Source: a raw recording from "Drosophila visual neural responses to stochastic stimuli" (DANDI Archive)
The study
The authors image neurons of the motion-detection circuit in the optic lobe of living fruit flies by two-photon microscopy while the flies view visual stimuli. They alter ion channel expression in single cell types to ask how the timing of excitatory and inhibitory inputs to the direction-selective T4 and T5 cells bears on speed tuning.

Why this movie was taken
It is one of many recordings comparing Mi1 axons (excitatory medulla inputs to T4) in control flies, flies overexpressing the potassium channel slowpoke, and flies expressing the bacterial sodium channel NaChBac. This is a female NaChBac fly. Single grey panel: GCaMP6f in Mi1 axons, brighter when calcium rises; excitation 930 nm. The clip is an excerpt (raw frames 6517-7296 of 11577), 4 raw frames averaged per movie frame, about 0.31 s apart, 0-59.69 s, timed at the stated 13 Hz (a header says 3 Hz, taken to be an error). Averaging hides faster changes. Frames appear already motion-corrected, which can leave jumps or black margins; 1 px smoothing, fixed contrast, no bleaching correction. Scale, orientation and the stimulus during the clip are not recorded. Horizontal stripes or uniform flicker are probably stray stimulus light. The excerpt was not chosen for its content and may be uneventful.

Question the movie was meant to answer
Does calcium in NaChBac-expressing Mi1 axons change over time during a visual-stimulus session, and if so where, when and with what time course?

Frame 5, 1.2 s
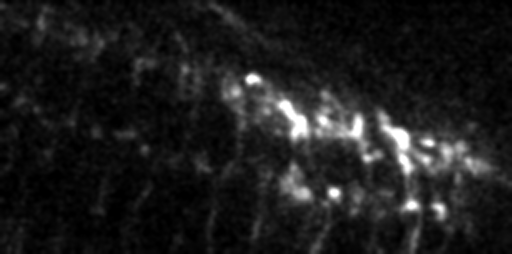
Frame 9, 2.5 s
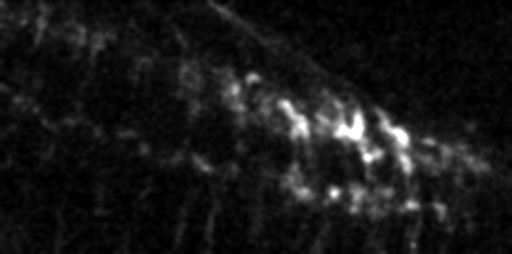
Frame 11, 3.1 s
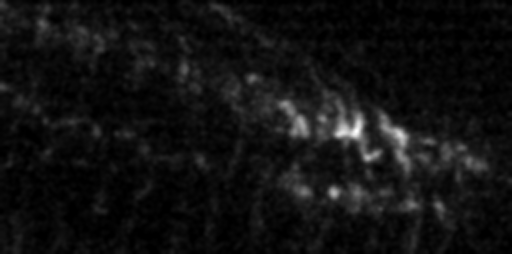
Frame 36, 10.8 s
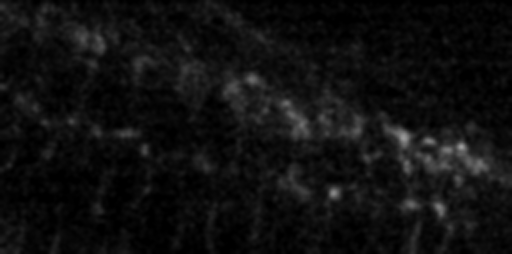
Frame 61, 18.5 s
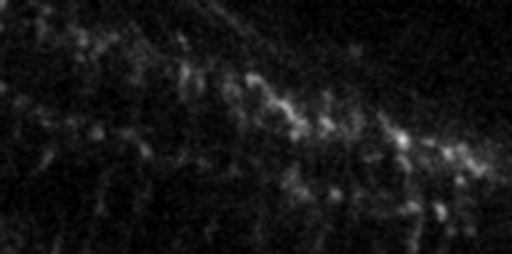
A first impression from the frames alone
Hidden rhythm of about 10 s: weak middle-column events fall between the three strong surges at similar spacing. The notes treat the three surges (about 1-3, 31-33 and 41-43 s) as isolated. The frames also show weaker raised states with similar membership: elongated and middle arbors at 11.7 s, with the U-shaped arbor still relatively prominent at 13.5 s; the U-shaped arbor, hooked neurite and elongated arbor at 21.8-22.2 s; and the U-shaped arbor alone at 53.2-54.2 s. Together these fall near 2, 12, 22, 32, 42 and 53 s. The starts of the widespread episodes given in the notes (5.8, 16.3, about 26-28, 36.0, possibly 46-48, 56.3 s) are spaced similarly and sit roughly half a cycle away. My inference is a repeating protocol of roughly 5 s stimulus and 5 s interval. The middle-column events would then be responses to the end of each epoch or to the interval screen, not random local inputs. The reading comes from six cycles by eye, and some events are weak.

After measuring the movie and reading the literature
Some fly neurons flare when flicker probably stops
In one fly, most imaged neurons are active in 5-second bouts that follow a 10-second schedule shared with three other flies, while a central patch of the same cell type flares up strongly just after three of six bouts end, weakly after two and not clearly after one.

The test that would decide this, alignment to stimulus records over the whole session, cannot be run: the schedule is not stored and only one minute is available.

Mi1 cells carry light-increment signals from each visual column to T4. In this NaChBac fly the left Mi1 columns are raised for about 5 s and quiet for about 5 s. Three other flies, one NaChBac and two slowpoke, have the same cycle, and all four fit a single 10.03 s session clock within 0.3 s (random phases do so in 0.4%). That is an external schedule, most likely 5 s of stimulus and 5 s of interval, and not an intrinsic oscillator.

The middle columns differ. After 3 of 6 predicted bout ends they surge (U dF/F 5.2, 3.7, 4.2), with U half-rise about 0.4-0.5 s after the end and nearly identical maps (r 0.91-0.97). After 2 more, at 11.7 and 21.8 s, a weaker event of similar shape appears (r 0.63, 0.75; 7-14% of surge weight). The sixth, at 53-54 s, involves only U, comes 2-3 s late and does not match (r 0.09). So the first reader's rhythm is right for five of six cycles at best, and securely for three.

Locking to bout ends survives correction for choosing the region (0 of 2000) and, for U and the hooked neurite, a common phase shift (0 of 33). It does not for the elongated and middle 315-335 arbors (15%), which are also active late in the bout. The weak cycles alone are borderline in U (p 0.049 raw, 0.011 flank-subtracted) and not significant raw in the elongated or middle arbors (0.13-0.63).

Could processing have made it? Averaging four raw frames blurs timing by 0.31 s, so order relative to the bout end is uncertain at about one frame. It cannot create 5-fold local surges or a 10 s cycle shared by flies. The excerpt limits the count to six cycles and could make the phase locking look cleaner than the session is. Registration, focus and duplicates are excluded. This is a single imaging plane; activity out of plane is unseen.

Why this patch responds at offset is untested. None of 3 other rhythmic movies shows it, including the other NaChBac fly, so a general NaChBac effect is unlikely; no control fly had a clean rhythm. NaChBac Kenyon cells can depolarise at the end of hyperpolarising steps (PMC12487611), a lead only. The rhythm is ordinary protocol and may be stated in the unread source Methods. What remains is an offset response in one patch of one fly.

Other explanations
1. Random local events that fall in gaps: against, region-corrected 0 of 2000 and U common shift 0 of 33. For: six cycles, half strong, elongated and middle arbors not specific under common shift (15%). About 10%.
2. Endogenous 10 s oscillator: against, one session clock fits four flies. About 2%.
3. Local feature in the interval screen at these columns' receptive fields: fits locality, and U falling last (half-fall 3.4, 33.8, 43.7 s against 2.5, 32.3, 41.8 s at the patch's left edge). Variable size and the cycle 6 failure need eye movement or state change. Untestable here; about 35% among mechanisms.
4. Release from surround suppression or network rebound: U weakly raised in bouts (0.14-0.57), so suppression was not shown. About 30%.
5. NaChBac rebound depolarisation: lead from Kenyon cells. Against: the other rhythmic NaChBac fly has none (maximum block 0.24 dF/F); no rhythmic control fly, no voltage. About 15%.
6. Motion, focus, stray light: uncorrelated shift, flanks unaffected, low background; foreground and background do correlate at 0.41, as expected from scattered fluorescence or light leak. About 2%.

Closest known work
PMC12487611 (passages opened) is nearest: NaChBac-expressing Drosophila Kenyon cells show prolonged depolarisations that can occur at the end of a hyperpolarising step, absent in controls. Same: NaChBac, fly neurons, response at offset. Different: cell type, voltage over >100 ms rather than calcium over about 2 s, current steps rather than vision, single cells rather than a patch. What is left as new: visually timed, patch-wide calcium surges in Mi1, in one fly, cause untested.
PMC13211874 (passages opened): Mi1 GCaMP6f returns to baseline at light offset; fast ON and slow OFF receptive-field parts. Same cell and indicator; no NaChBac, no offset surge in passages read.
PMC6079023 (abstract only): hyperpolarising Mi1 through L1 lowers calcium; rebound not mentioned.
Arenz et al. 2017: seen as a citation only.

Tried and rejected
Plain U autocorrelation: weak at 10 s. Background light as stimulus readout: inconsistent peaks, contaminated by fluorescence. Zero-lag flicker match to other5: r 0.05-0.17 in flanks and -0.40 in U, so a shared moment-by-moment sequence is not shown. Late-gap baseline over all cycles: inflated by surge decays (U SD 18.3) and put the weak U events at 1 SD or less; replaced by quiet gaps. Bout ends from flank threshold: spill in cycles 4 and 5 (31.7, 41.5 s), so predicted ends used; the first end is extrapolated. Small post-offset rises in other movies: at least 0.5 dF/F in two or more cycles in 6 of 441 blocks of other5 and 24 of 441 of other6, best read as decay after the bout. Other3's large events (0.6, 14.2, 24.6, 31.7, 43.1, 53.2 s) are too uneven for the 10 s clock; other4 has large image shifts.

